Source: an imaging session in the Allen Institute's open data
# What the interneurons of visual cortex do with a change the mouse ignores

A mouse early in training sits before a striped screen. Every nine seconds or so the stripes turn through a right angle, and a prompt lick would earn water. This mouse lets nine changes in ten go by. The inhibitory neurons of its primary visual cortex register them anyway, and stay occupied long after the moment to answer has passed.

They give a brief volley, and then many quieten for seconds. About a second into that lull, on nearly half the ignored changes, the inhibitory network pulses together a few times at close to 4 Hz. The pulses run through every depth recorded, but they lift the surface cells most, while a set of deeper cells sinks further. If the mouse moves or drinks, the pulses rarely come. Meanwhile a patch of deep interneurons keeps reporting, apparently, where the stripes lie, for as long as they stay on the screen.

## The circuit and the experiment

Cortical interneurons release GABA and come in several families. Parvalbumin (PV) cells inhibit the cell bodies of excitatory neurons, and somatostatin (SST) cells inhibit their dendrites. VIP cells mainly inhibit SST cells, which inhibit them in return. Layer 1, just under the surface, has its own interneurons, including neurogliaform cells. Here all families carried the calcium indicator jGCaMP8s. They can be watched side by side, but no cell's family is known, and every family name below is a guess.

The recording follows 507 interneurons for an hour in one four-month-old male mouse. They lay in a column 400 µm wide, at eight depths from 42 to 314 µm, roughly layer 1 to the bottom of layer 2/3. Layer 1 is represented by one plane, which drifted about 10 µm. Each cell was sampled about 11 times a second. Activity is given as fluorescence above a cell's baseline (ΔF/F, in percent), and differences as percentage points.

In this first stage of the Allen Institute's change-detection task, a stationary grating fills the screen continuously (Garrett et al., 2020, eLife). It took four angles, 0°, 90°, 180° and 270°, and changed 340 times. The mouse showed no sign of knowing the rule. It licked in time after 30 of 316 changes that required an answer (9%), and after 6 of 42 sham changes, when the grating stayed put (14%). The other 24 changes came with free water, which it typically began licking within about half a second. It fidgeted on its wheel but almost never ran. That leaves 286 unanswered, or "ignored", changes, 144 of them with the mouse still throughout.

## A volley, then a lull

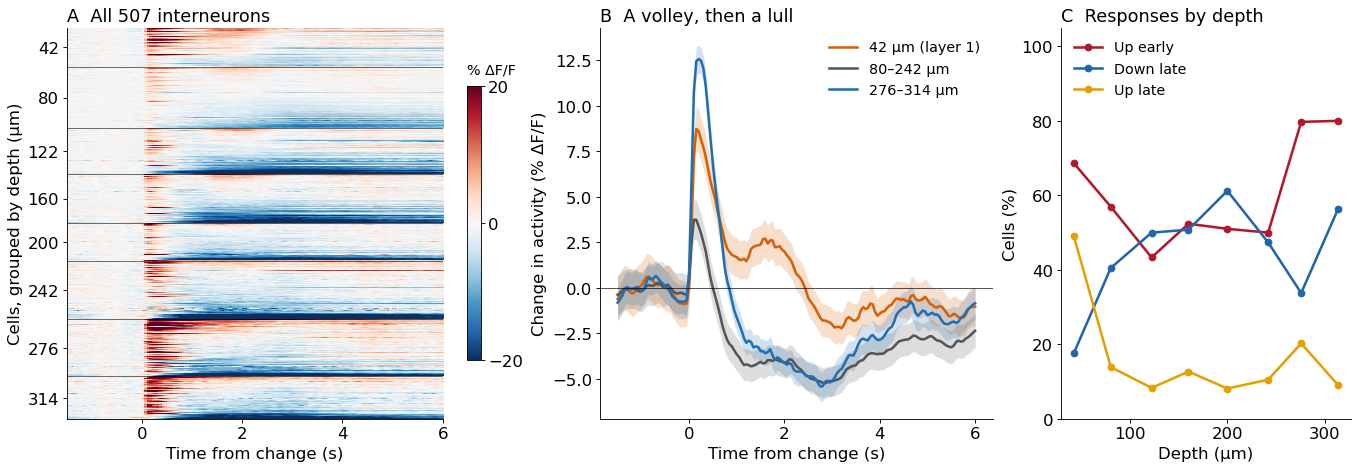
*Responses to ignored changes. "Early" is 0.1–0.4 s after the change and "late" is 1–3 s. Shading around curves in all figures is the standard error across trials.*

About 0.15 s after a change, the population reached its peak. In all, 305 cells (60%) were reliably excited. The volley was strongest at the two ends of the column. At 276–314 µm it recruited 80% of cells and averaged 11.6 points. In layer 1 it recruited 69% and averaged 7.7 points. In between, it recruited 51% and averaged only 2.8. Removing all the glow from surrounding fibres preserves this order of sizes, but brings layer 1's share of cells close to that of the middle depths.

Then the sign reversed. From one to three seconds after the change, 225 cells (44%) were below their earlier level and only 81 (16%) were above it. Mean activity went from 19% before the change to 24% in the volley and 15% in the lull. It was lowest near three seconds and was still recovering at six. Layer 1 was the exception: 49% of its cells were raised during the lull, against 12% of the cells beneath.

Both phases were about the same size when the mouse was still, and sham changes produced neither. The volley alone distinguished a change from no change at 97% of held-out test moments. Whatever kept this mouse from answering, its visual cortex had the information.

The deep volley is probably feedforward inhibition, driven by nearby layer 4 and the thalamus. The lull may reflect a loss of excitatory drive, or interneurons inhibiting one another. It need not mean that excitatory cells are set free, since they may be falling quiet too.

## A second later, the network pulses

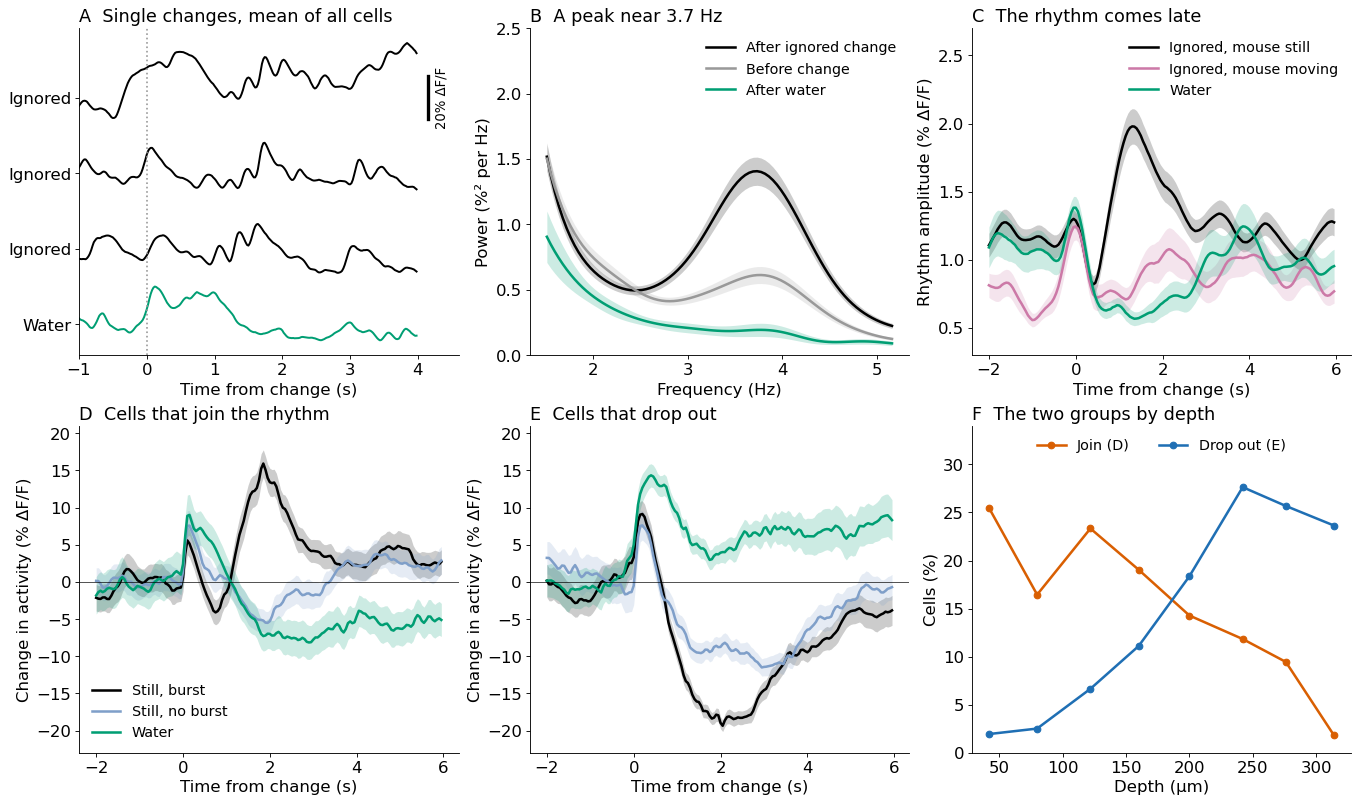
*A: three strong bursts and one rewarded change. B, C: the rhythm in the mesh of inhibitory fibres around the cells. D–F: the cells whose overall activity rises most ("join") or falls most ("drop out") in spontaneous bursts between changes.*

The lull hides a rhythm at 3.7 Hz. A typical burst began 0.9 s after the change, peaked near 1.3 s and lasted three or four cycles. Weaker rhythmic activity came and went between changes, but an ignored change raised its amplitude by 59% in the inhibitory fibres and 45% in the cell bodies. Counting as a burst anything stronger than nine in ten comparable moments without a change, bursts followed 127 of the 286 ignored changes (44%).

The change made a burst likely without setting its beat. The pulses fell at different times on different trials and so vanish from an average. Neither the grating's angle nor the size of the first volley predicted how strong a burst would be. Within a burst, however, the column acted as one. Of the 482 cells that measurably followed the rhythm, 99% kept within a quarter cycle of the common beat. About four cells in five still followed it with the fibres' glow fully removed. Like the volley, the pulses were largest at the two ends of the column: about 4 points in layer 1 and 5 at 276–314 µm, against 3 in between.

Bursts went with stillness. They followed 51% of changes when the mouse was still, but only 1 of the 54 that brought water. This looks like an effect of reward, yet fidgeting did nearly as much: with no water and similar wheel movement, bursts followed just 5 of 53 changes. An active state is the simplest explanation for both.

Shaking of the brain is an unlikely source, because the rhythm was weakest during licking and movement. Nor is it a faster heartbeat disguised by slow sampling. The depths were scanned at slightly different instants, and the delays between them fit a true frequency near 4 Hz.

Other work has described visually evoked 3–5 Hz oscillations that make mouse visual cortex less responsive (Einstein et al., 2017, Journal of Neuroscience). The bursts may be the same event, although that study found it equally often at high and low arousal. Rhythms in this band have been tied to the loop between thalamus and cortex and likened to the human alpha rhythm (Nestvogel and McCormick, 2022, Neuron), but their source is debated. Familiar stimuli also evoke a rhythm near 5 Hz, but that one is tightly locked to the stimulus (Gao et al., 2021, Journal of Neuroscience), unlike the bursts here.

## The bursts lift layer 1 and lower a set of deeper cells

Sharing a beat did not mean sharing a level of activity. With the mouse still, 202 cells were more active the stronger the burst, and 23 were less active. The share that gained fell from 63% in layer 1 to about a third in the three deepest planes. Nineteen of the 23 losers lay at 200 µm or below, but even there gainers outnumbered them. This was a stable trait: a cell's behaviour in spontaneous bursts predicted its behaviour in evoked ones (correlation 0.88 across cells).

The two extremes of this spectrum, 76 cells each, show the contrast. The cells that gain most, the joiners, had a median depth of 122 µm, though about a third lay at 200 µm or below. They rose by 11 points after a change with a burst and fell by 4 after a change without one. The cells that drop out had a median depth of 242 µm. They fell by 9 points without a burst and by 18 with one.

The late excitation of layer 1 is therefore not a slow visual response in the ordinary sense. Layer 1 cells rose by 7.6 points when a burst occurred and hardly changed when it did not, although the screen did the same thing in both cases.

Water reversed the pattern. After free water the joiners fell by 5 points and the deep group rose by about 4. Earned water acted in the same directions, and across all cells the effects of the two kinds of water correlated at 0.91. The deep group was at least as active when the mouse merely fidgeted, so these cells cannot be called reward cells on this evidence.

One possible mechanism is release from inhibition. In auditory cortex, SST cells hold layer 1 interneurons in check (Abs et al., 2018, Neuron). If the cells that drop out include SST cells, their silence would free superficial cells to follow a rhythmic input. It cannot be the whole account, because the deep group also fell, by half as much or more, on trials where the joiners never rose.

## Deep interneurons seem to hold the position of the stripes

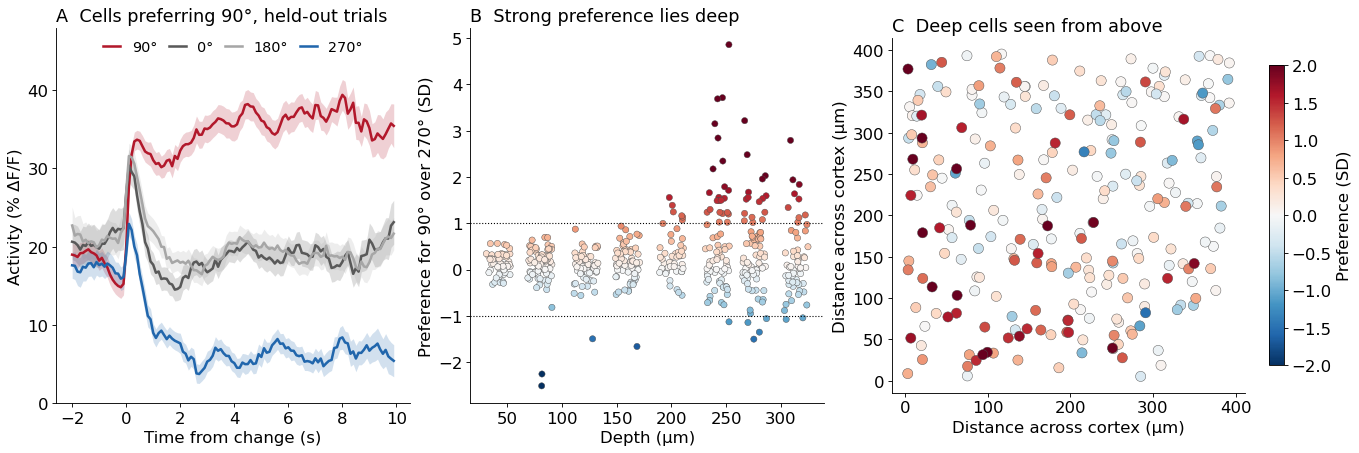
*Sustained responses. Preference is the difference between the 90° and 270° gratings, 2–6 s after onset, in units of trial-to-trial standard deviation (SD).*

Turning a grating through 180° leaves its orientation the same and can only alter where the light and dark bars fall. Interneurons that pool many differently tuned neighbours might be expected to miss that difference. Yet 223 cells (44%) distinguished 90° from 270° in their sustained activity, and 65 did so by more than one standard deviation.

These strong preferences were lopsided. Fifty-four cells favoured 90° and only 11 favoured 270°. All 54 lay at 200 µm or deeper, where they made up 21% of the interneurons. On trials not used to pick them, such cells sat at 36% during the 90° grating and 6% during 270°. The two perpendicular gratings left them midway, at 18% and 19%. One orientation thus gave both their highest and their lowest activity, and a measure of orientation tuning that pooled the two would find almost nothing.

The cells were also unevenly spread. They made up 40% of deep interneurons in the third of the field toward one corner, and 11% in the opposite third, about 260 µm away. Shuffled positions never produced so clear a gradient in 1,000 tries. About a third of all cells also distinguished 0° from 180°, but only 12 did so strongly.

The signal lasted. The gap between 90° and 270° was half formed at 0.5 s. It measured 30 points at 4–7 s and 36 points at 10–15 s, on the dozen or so occasions when these gratings stayed that long. Firing estimated from the calcium signal suggests that the difference halves after an initial peak and then holds. The whole population identified which of the four gratings was showing on 83% of held-out trials during the volley, and on 96% five seconds later. Knowing only the previous grating would give 50%. Superficial cells alone reached 94% at five seconds, so their many weak preferences add up.

Preferences agreed between the two halves of the hour (correlation 0.90) and persisted when the mouse was still. Surrounding fibres leaned the same way, but the signal in the cell bodies was about three times larger, which argues against contamination or stray screen light.

The likely explanation is geometric. In the standard protocol each bar is about 12° wide, and this small piece of cortex views only a small part of the screen. One grating may lay a dark bar over that spot and its partner a light one. The deep interneurons would then be reporting local brightness. Mouse visual cortex also contains patches that favour light or dark (Tring et al., 2022, Nature Communications), which could contribute. Receptive fields and eye position were not available, so these accounts remain untested.

## Most interneurons are quieter while a grating stands

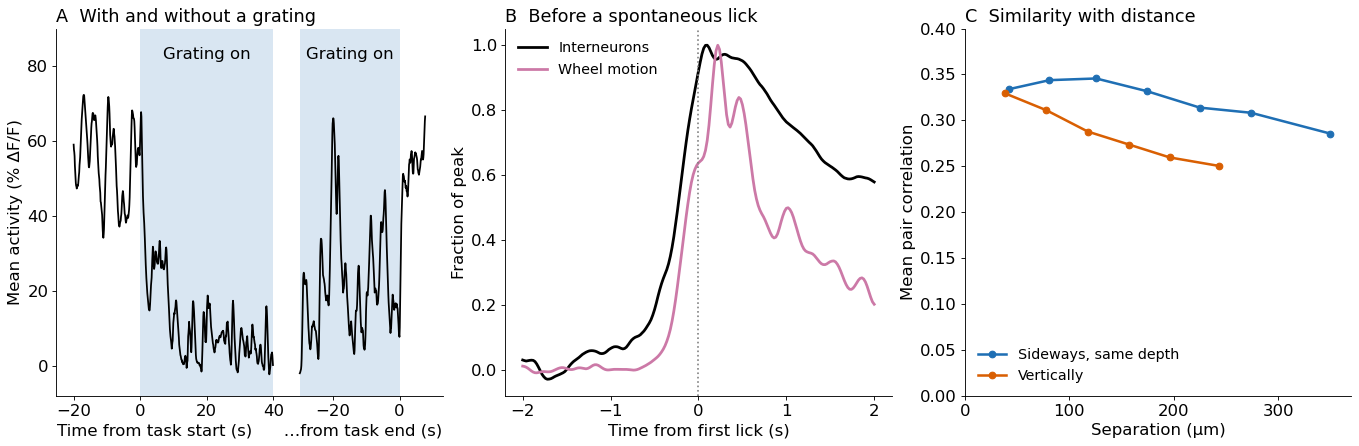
*A: mean activity at the two ends of the task. B: activity and wheel motion around licks made away from any change or reward. C: correlation between pairs of cells over the hour.*

One of the largest differences was between a grating and a presumably blank screen. Mean activity was 55% in the 19 seconds before the task and 54% in the first 7 seconds after it, and it stayed high until the recording ended 13 seconds later. During the task it averaged 18%. It dropped within seconds of the first grating and jumped back when the last one ended. Seventy percent of cells were above their task average in both blank periods.

Bleaching cannot explain a fall that reverses an hour later. Movement does not explain it either: the wheel was almost still for those 7 seconds, and no equally long stretch of the task with similar movement reached these levels. There were only two short blank periods, however, and a change in arousal may have contributed.

VIP cells are known to prefer weak stimuli and to be suppressed by strong contrast, with SST cells showing the complementary preference (Millman et al., 2020, eLife). That fits part of this effect, though 70% is too many cells to be VIP cells alone. The volley, lull and bursts all seem to play out in a network already held well below its blank-screen level.

## Interneurons stir before the mouse licks

The mouse often licked for no visible reason. Before 150 such bouts, interneuron activity began climbing about 0.45 s ahead of the first lick and was halfway to its peak 0.24 s ahead. In all, 414 cells (82%) rose before the tongue reached the spout, and only 7 fell. The peak, 18 points, was more than twice the population's response to a change of grating.

This is probably not a decision to lick. The wheel began to move as well, only about 0.1 s behind the cells. Fidgets with no lick recruited nearly the same cells in the same proportions (correlation 0.88). The rise did survive in the 88 bouts with little preceding wheel motion, but movements of the face could have come earlier still. The likely source is a general signal for movement and arousal, carried by acetylcholine or by long-range cortical input. The rhythm's amplitude roughly halved during these bouts, as it did with water.

## Depth separates cells more than sideways distance

Such shared swings made the interneurons broadly alike. One common fluctuation accounted for 32% of their variance on a half-second timescale, and 92% of pairs were positively correlated. Close neighbours in adjacent planes correlated at 0.33. A sideways separation of 180–280 µm lowered this only to 0.31, while a similar vertical separation lowered it to 0.26. The difference is modest but exceeded every shuffle of cell positions.

So an interneuron tends to resemble a distant cell at its own depth more than one equally far above or below it. This holds mainly near the surface. Layer 1 cells correlated with one another at 0.42, whereas the deepest cells resembled one another (0.24) no more than they resembled layer 1 (0.25). The pattern probably reflects the layered arrangement of interneuron families and of their inputs.

## An hour of repetition does not wear the responses down

A circuit shown the same four patterns hundreds of times, mostly without consequence, might be expected to habituate. This one did not within the hour, though it may have done so on earlier days, since the protocol introduces gratings before this stage. In the excited cells the volley measured 9.0, 9.4 and 11.4 points in successive thirds of the hour. The slight growth depends on the choice of baseline, but there was no decline. The lull stayed at 3.7 to 3.8 points. Bursts followed 53%, 49% and 52% of changes in the still mouse. The volley was at most slightly larger after long waits than after short ones, about 11 points against 10.

The mouse's performance was just as flat, with 14 earned rewards in the first half and 16 in the second. This session therefore shows, for one animal, the circuit before the task has been learned. A guess for later sessions follows from it. As the mouse begins to answer changes, the late bursts and the second wave in layer 1 should largely disappear, because they are already rare when it moves or drinks. That could look like learning in the cortex without any of its synapses having changed.

